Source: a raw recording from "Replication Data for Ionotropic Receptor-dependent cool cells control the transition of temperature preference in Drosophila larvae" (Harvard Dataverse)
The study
The authors ask whether temperature-sensing neurons called dorsal organ cool cells (DOCCs) contribute to the different temperature preferences of early and late third-instar larvae.

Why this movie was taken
It is one of 21 recordings made to compare DOCC calcium at 72 and 120 h after egg laying; this animal is 72 h (early third instar). The head of a live Ir21a-Gal4;UAS-GCaMP6m larva is held in PBS between slide and coverslip. There are three DOCCs per side, each with a dendrite bulb; not all need be in view, and none is marked. Grey is GCaMP6m (brighter = more calcium) plus background, probably autofluorescence. Single panel; each frame is a maximum projection of a confocal z-stack; 0.298 µm/pixel. 87 frames, 2.53 s apart, 0 to 217.6 s. Nominal temperature: about 26 °C for 30 s, then cooling towards 14 °C at 30-60, 90-120 and 150-180 s (about frames 13-25, 37-49, 60-72, counting from 1), each followed by 30 s of rewarming. The actual trace is unknown and may be offset by several seconds. Contrast is fixed for this movie alone. There is no motion correction, so movement or focus shifts can also change brightness.

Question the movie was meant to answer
Does fluorescence in the labelled neurons change during the temperature cycles, and if so when, in which direction, and how consistently across cycles?

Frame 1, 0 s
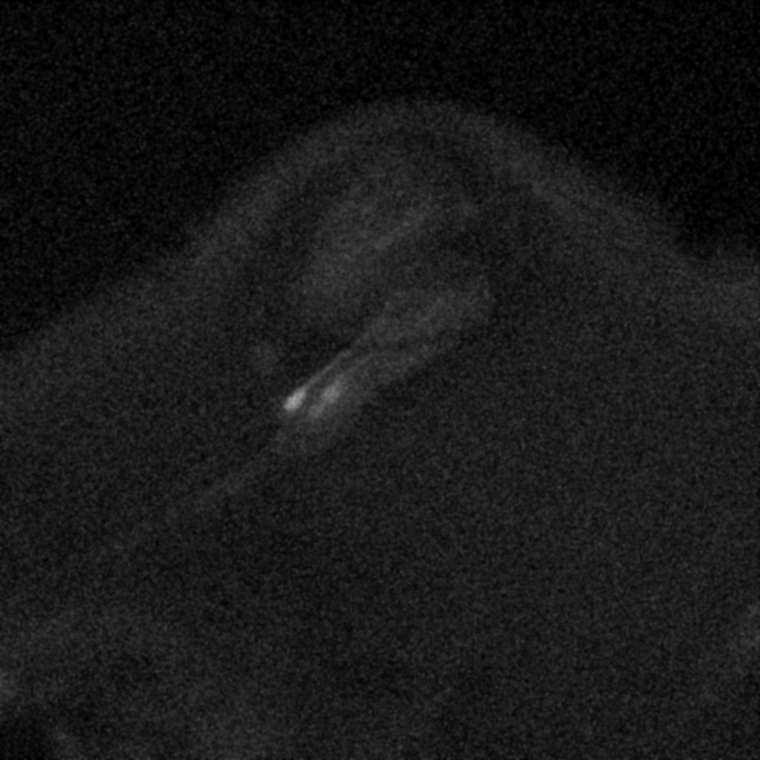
The dorsal organ cool cells are temperature sensors in the larval head, here sitting at warm rest before the first nominal cooling. Each is a bipolar neuron: a cell body in the dorsal organ ganglion sends a dendrite forward to end in a bulb inside the head, rather than in the organ's dome as the neighbouring warm cells' dendrites do (PMC11459462), and an axon back to the brain. Other work shows that cooling depolarizes the bulbs through Ir21a, acting with Ir25a and Ir93a (PMC5052030), while warming lowers calcium in the cell bodies (PMC4851551). Depolarization lets calcium in, probably partly through voltage-gated channels, and GCaMP6m reports that calcium.

The experiment asks whether three cooling-rewarming cycles drive calcium up and down in this early third-instar animal, and whether the response repeats. Cells that track the direction of temperature change could tell a crawling larva when it is heading into the cold.

In this frame, two elongated bright bodies lie side by side, probably two DOCC somata; a third is not resolved. Thin processes run forward from them, probably dendrites, but no bulb stands out. A faint strand leaving the opposite end is probably the axon bundle. Both somata already stand well clear of the ganglion tissue. Calcium need not be at its floor here: on a falling ramp from 33 °C, two of the three cells switch on near 32 °C and the third near 26 °C (PMC11459462). One frame cannot separate calcium from reporter level or focus.

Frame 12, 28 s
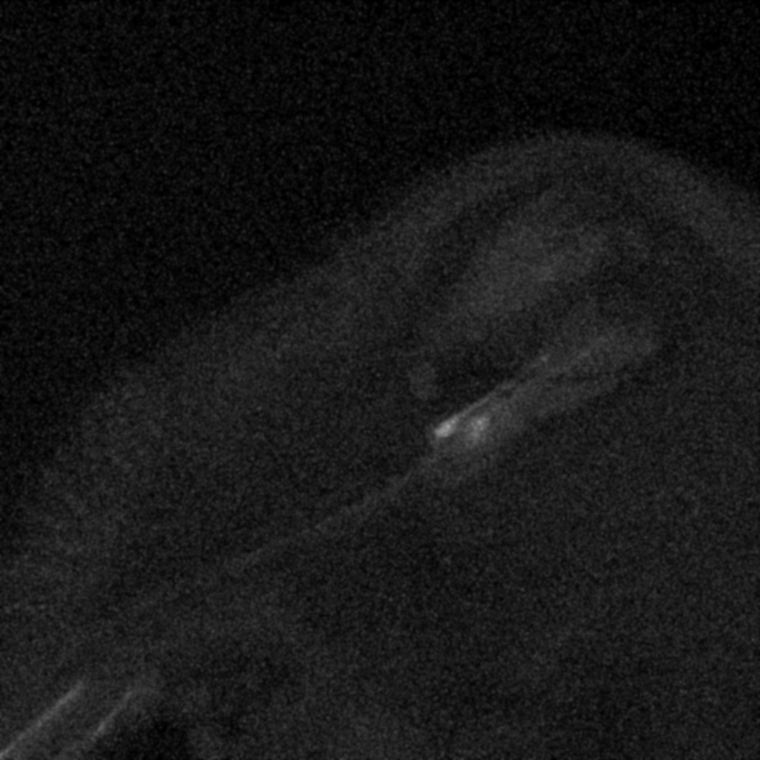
The cool cells stay at rest, as expected while the nominal temperature is still warm. The two somata remain only modestly brighter than the tissue around them, and their small ups and downs are no larger than focus and movement would produce, so there is no sign of a calcium rise before cooling. This stretch provides the baseline.

What changes is the animal: the larva swings and deforms its head, probably by contracting body-wall and head muscles against the coverslip. The ganglion is carried along, and its somata look rounder around 18 s, then elongated again, which suggests compression or tilt. At that moment a fainter body beside the pair could be the third DOCC or the base of a dendrite.

Between about 10 and 18 s the head's movement also brings a second bright cluster into view, probably the opposite dorsal organ's DOCCs. The strand behind the somata is now traceable farther back, supporting its reading as the axon bundle.

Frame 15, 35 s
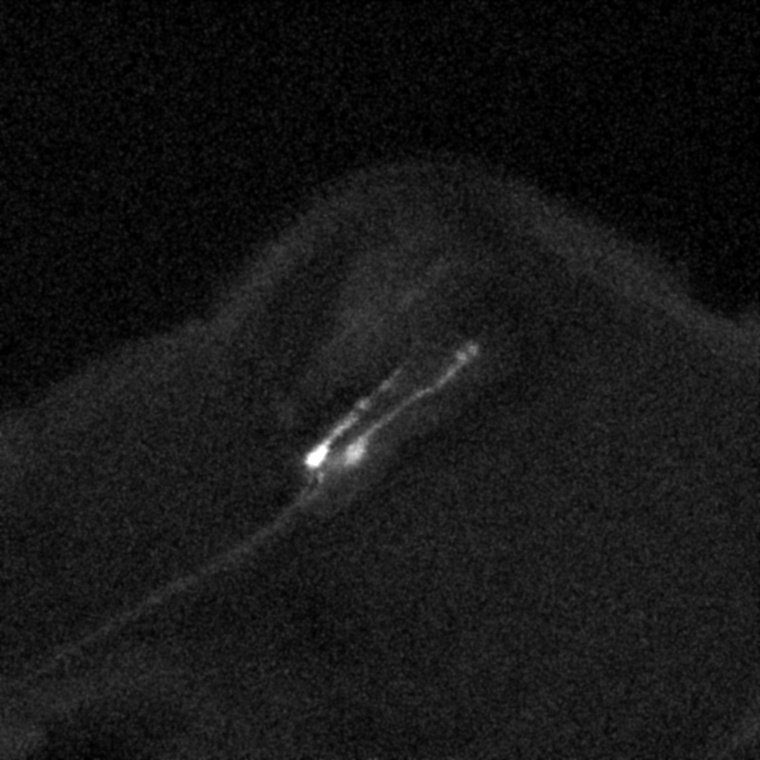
The cool cells switch on, with calcium rising steeply as nominal cooling begins. At 30 s both somata are already slightly brighter than at any earlier time, while the head holds nearly the same pose as at 28 s. By 33 s the cluster is intense, though smeared by head movement, and by 35 s one soma is near display saturation and its neighbour has risen less. The surrounding tissue does not brighten with them, so a calcium rise is the likeliest reading, although refocusing as the head shifts may sharpen the dendrites and add to the difference between cells.

GCaMP6m now fills both dendrites, and one ends in a small paired swelling, probably one or two of the sensory bulbs. Cooling probably opens the Ir21a-dependent pathway there, and depolarization spreading to the soma would recruit voltage-gated calcium entry; frames 2.5 s apart cannot show that order. If the timing is accurate, the temperature has fallen only a degree or two, suggesting sensitivity to the onset of cooling rather than to deep cold.

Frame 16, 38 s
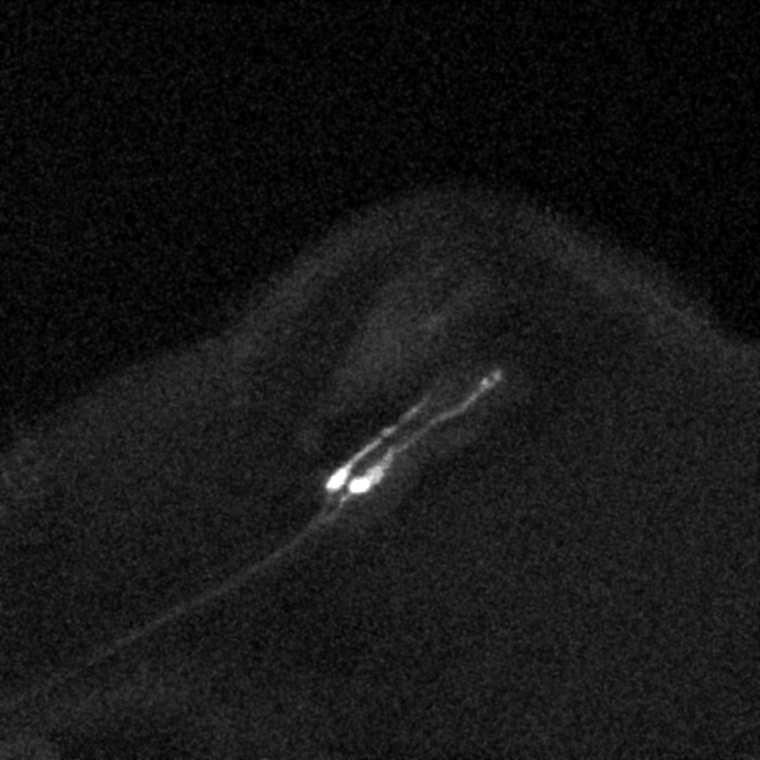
The cool cells' response spreads across the cluster while nominal cooling continues. The soma that led at 35 s stays intensely bright, and a second body just beside it, only a faint haze 2.5 s earlier, now matches it on the display. The moderately bright soma seen before still sits slightly ahead of this newcomer, merging with it, so the cluster probably contains three DOCCs rather than two. The earlier "neighbour" would then be the third cell, still less bright than the others.

The late riser may have a higher threshold or slower calcium entry, but the shifting head could equally have brought it into the imaged stack. Because the two brightest somata are near display saturation, their peaks cannot be ranked.

The paired swelling at the dendrite tip persists, which favours two bulbs over one. Dendrites and bulbs change little, so the new gain is mainly somatic. Two short strands join behind the somata, consistent with axons entering a common bundle.

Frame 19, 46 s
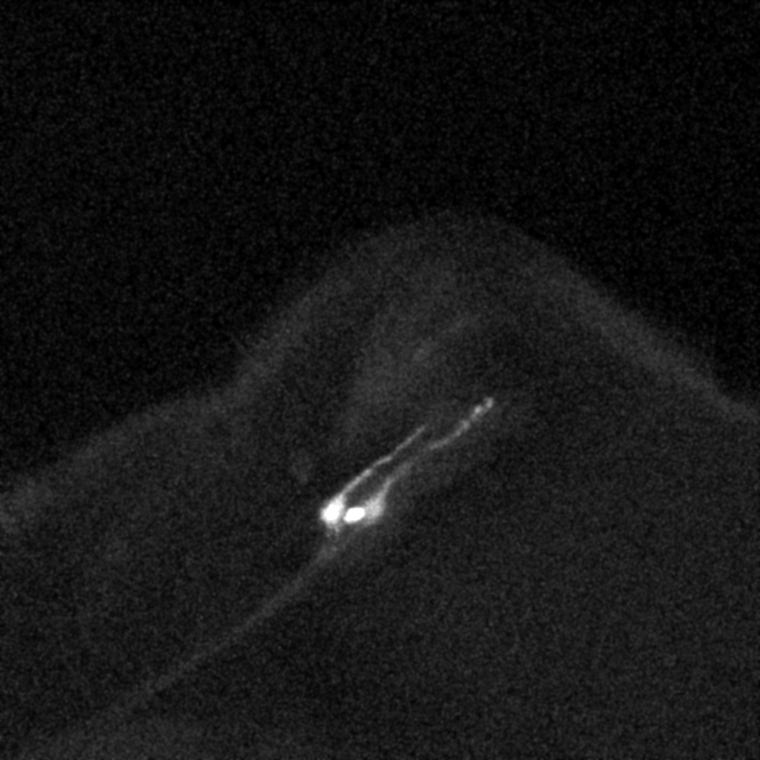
The cool cells hold their calcium high through the middle of the nominal cooling ramp. The two leading somata stay near display saturation, so a modest further rise or sag would be hidden, but neither drops back toward rest. GCaMP6m would probably have dimmed noticeably over 8 s after a single brief calcium pulse. Continued entry, driven by falling temperature or by cold itself, is therefore the likelier explanation; the ramp alone cannot separate the two.

The third soma is now easier to accept as a separate DOCC: it remains dimmer, and by 46 s the shifting head has turned the cluster so that three bodies lie almost in a row. Its lower signal may mean weaker calcium entry, less reporter or poorer focus. Other work recognises two A-type DOCCs and one B-type, the B-type lying furthest forward, usually responding more slowly and carrying less somatic IR93a (PMC11459462). This soma's forward position fits the B-type, but it had brightened by 35 s, so it was not clearly slow and the identification is a guess.

At 40 and 43 s, two fine processes beside this soma converge ahead of it, suggesting that two dendrites run together to the paired swelling, which supports two bulbs. The other dendrite fades before its tip, probably leaving the imaged stack.

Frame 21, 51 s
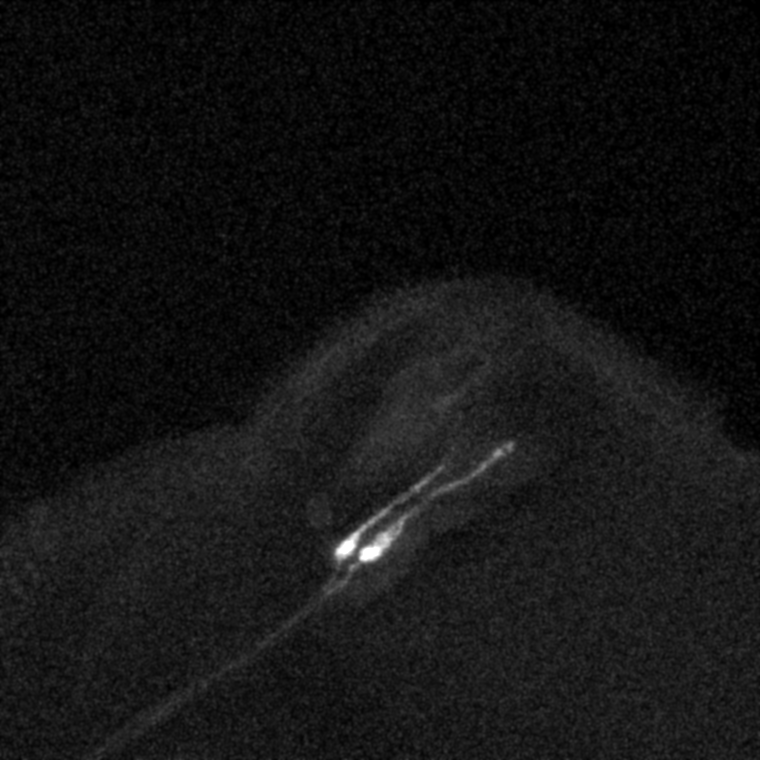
The cool cells keep their calcium elevated about two-thirds of the way through the nominal cooling ramp, now some 16 s after the strong rise. The near-saturated cores of the two leading somata have shrunk step by step since 38 s, by about a fifth in area, while the unsaturated third soma holds its level. A slight sag in the leaders is therefore possible, although head movement and focus could also trim their cores. The largely sustained signal still fits continuing depolarization, which would let the neurons keep reporting that the animal is cooling.

The head turns again and lengthens the cluster along the dendrite axis, placing the dimmer third soma directly ahead of one bright cell. Its persistently lower signal through these changes of pose makes focus alone a weaker explanation, leaving lower calcium or less reporter.

Two axons now emerge separately behind the somata and merge into a bundle traceable far toward the brain. This confirms the cells' bipolar layout, but its sharper outline probably reflects the turn rather than new axonal calcium entry.

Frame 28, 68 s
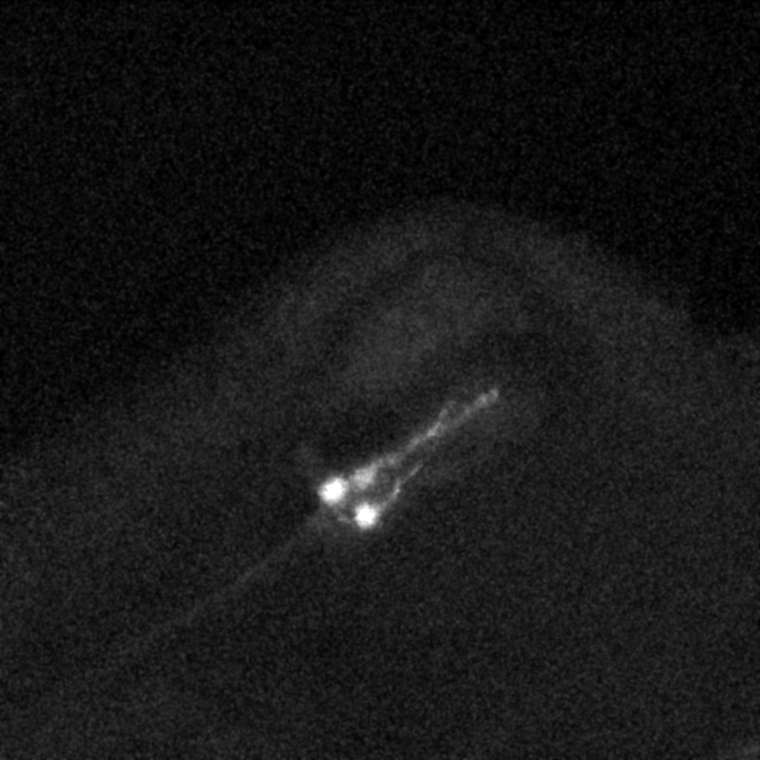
The cool cells stay strongly loaded with calcium through the end of nominal cooling at 60 s and into the first 8 s of rewarming. Both leading somata remain near display saturation at 68 s, so any early decline could be hidden, but no shut-off is visible. Warming should reduce the depolarizing drive. The sample may therefore be lagging the nominal temperature or still be cold enough to excite the cells, or calcium clearance and GCaMP6m decay may be outlasting that drive.

The second dendrite, which faded short of its end earlier, can be followed at 63 and 66 s to a faint tip close to the paired swelling, supporting the view that it had left the imaged stack. By 68 s the head has moved and the somata look rounder and well separated: two bright, one dimmer. This strengthens the count of three DOCCs and the third cell's weaker signal. The axon bundle's simultaneous fading is more likely defocus than calcium loss.

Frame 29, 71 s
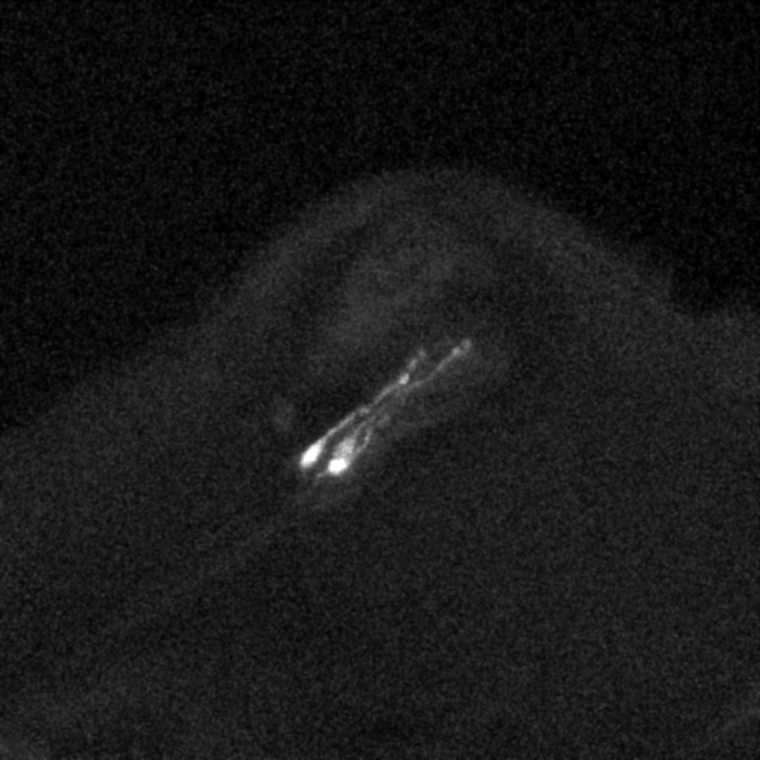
The cool cells still hold high calcium about 11 s into nominal rewarming. Both leading somata keep near-saturated cores, and the third remains dimmer, so warming has not visibly silenced them yet. The bright cores look a little smaller at 71 s, but the somata have also gone from round to elongated as the head turned, so this is not good evidence of calcium clearance. Thermal lag or slow clearance and reporter decay remain possible.

The turn exposes the sensory end better. One leading soma's dendrite runs forward to a bright bead, where another process meets or crosses it. Beyond this, two branches diverge, one to the paired swelling and one to a shorter, beaded tip, probably another bulb. Separate endings fit several DOCCs sharing a dendrite tract, but the overlap prevents matching each tip to a soma. The axon bundle is fainter still, probably because it has tilted out of the imaged stack.

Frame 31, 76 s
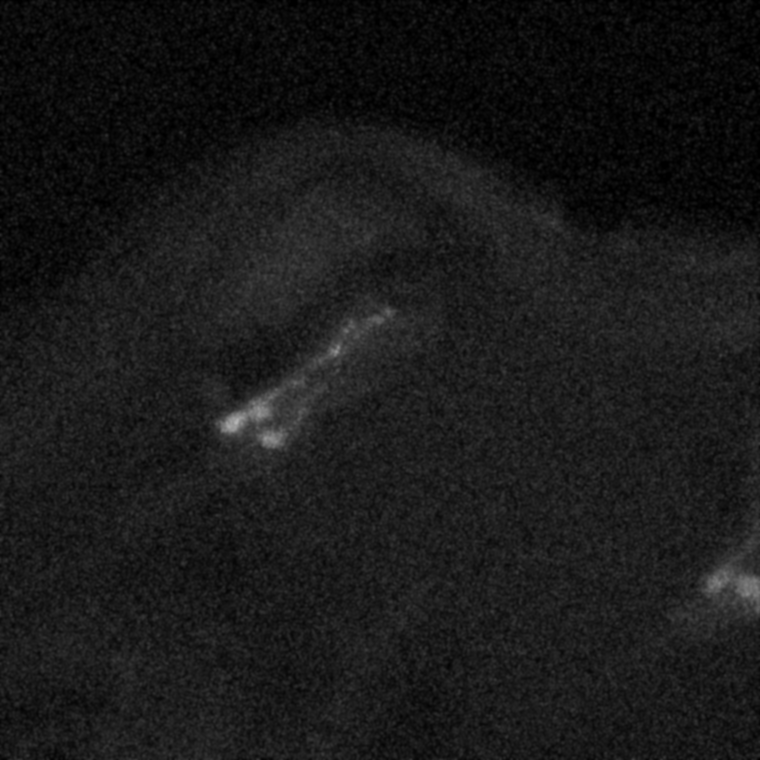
The cool cells now appear to be switching off, about 13-16 s into nominal rewarming. Both leading somata lose their saturated cores by 73 s and dim further by 76 s, and the dendrites fade with them while the surrounding tissue changes little. Warming probably closes the Ir21a-dependent pathway, so calcium entry stops and pumps clear the ion. The abrupt fall after a long plateau makes slow clearance or reporter decay a weaker explanation for the late high signal; thermal lag or persisting cold drive fits better.

The head also shifts and rolls, softening the cells' outlines, so defocus may exaggerate the drop. The third soma dims less and now lies beside the other leading cell, nearly matching its neighbours, as expected if it had gained less calcium.

The movement brings in a second cluster of at least two bodies, probably the opposite DOCCs, but their earlier cooling response was out of view.

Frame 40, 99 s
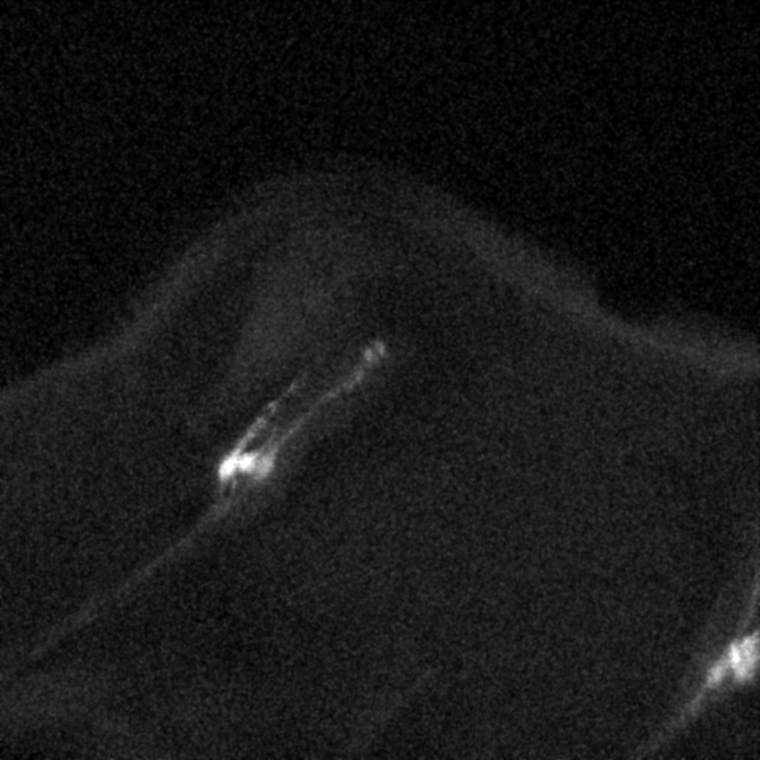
The cool cells finish switching off during rewarming, dropping below their starting level, then fire up again as the second cooling begins. From 81 to 91 s the somata sink almost into the surrounding ganglion tissue and the dendrites all but vanish. The leading soma now stands only a small fraction as far above that tissue as it did at 0-28 s. The head holds a fairly steady pose and the tissue stays visible, so calcium loss, rather than the roll at 76 s, probably explains most of the drop. Warming thus appears not only to clear the earlier load but also to quiet calcium entry that was present at the start. Alternatively, the sample may have begun slightly cooler than the temperature it rewarms to.

At 91 s, just after nominal onset, they are still quiet. By 96 s two somata are clearly brighter, and by 99 s the cluster is intense, with dendrites, paired swelling and axon bundle refilled. The head moves during this rise, exaggerating its steepness and hampering comparison of onset with the first cycle.

The opposite cluster, now in view, also dims to below its level at 10-18 s and then brightens over the same period. This bilateral timing supports a shared thermal drive and makes local focus a weaker explanation.

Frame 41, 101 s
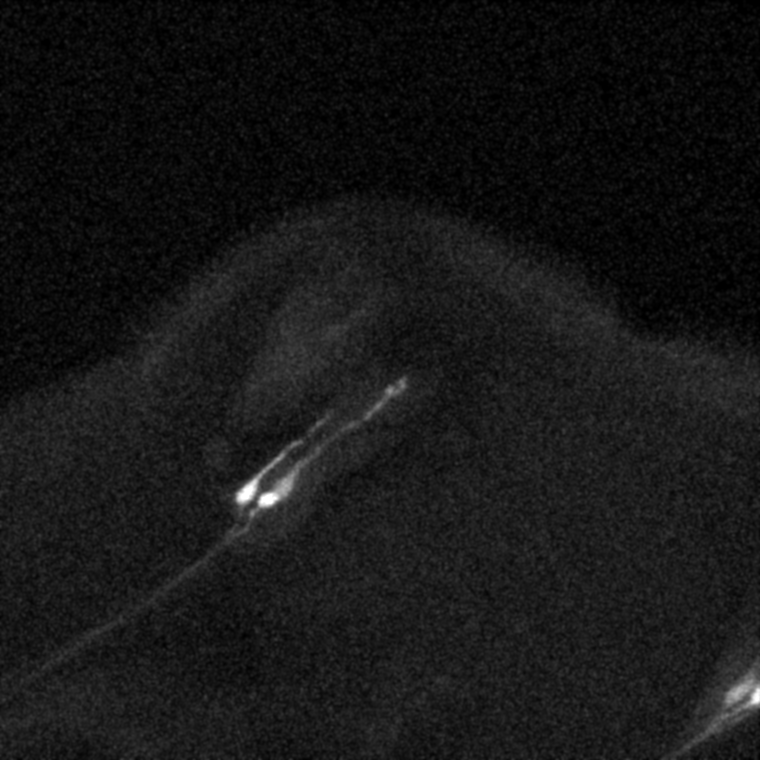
The cool cells hold the calcium they regained in the second cooling, about 11 s after its nominal onset, but at a lower level than in the first. Both leading somata again have near-saturated cores, yet these cover only about half the area they did at 38 s. The third, lying just ahead of one of them at the base of its dendrite, is clearly dimmer. The ranking is the same as in the first cycle, so the cells appear to repeat their relative response strengths as well as the direction of the response. Cell-specific calcium entry or reporter level would explain that better than chance focus, though saturation still hides any difference between the two leaders. Partial desensitization could explain the smaller signal, but bleaching or a slightly different focus could too.

The head has steadied, so the somata, dendrites and axon bundle look sharper and thinner than at 99 s. That is mostly less motion blur during the z-stack, not new calcium in the processes. The paired swelling remains at the dendrite tip, and two axons join behind the somata. The opposite cluster also stays bright as it slips partly out of view, so the response remains bilateral.

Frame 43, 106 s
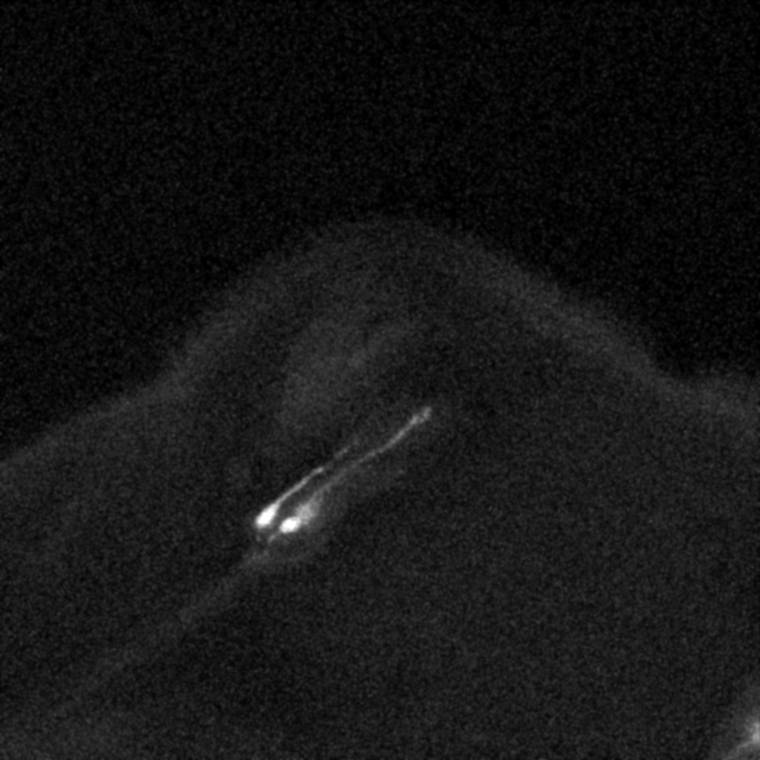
The cool cells hold their calcium high halfway through the second nominal cooling ramp, repeating the shape of the first cycle's plateau at a lower level. Both leading somata keep near-saturated cores about 7 s after the cluster became intense, though these are less than half the area seen at the same phase of the first cycle (46 s). Continuing cold-driven entry probably still balances pumping and buffering, although saturation could hide modest adaptation.

The third soma becomes softer and slightly dimmer by 106 s. The axon bundle blurs into a broad, faint strand over the same interval, and the dendrite running beside the third soma also weakens near its base. With the head drifting and tilting, these structures have more likely slipped partly out of focus than lost calcium. The third cell's ranking stays the same, but its apparent dimming should not be read as adaptation.

The paired swelling still marks the sensory end of one dendrite. The opposite cluster is slipping out of view, so its fading cannot test whether the bilateral response is being sustained.

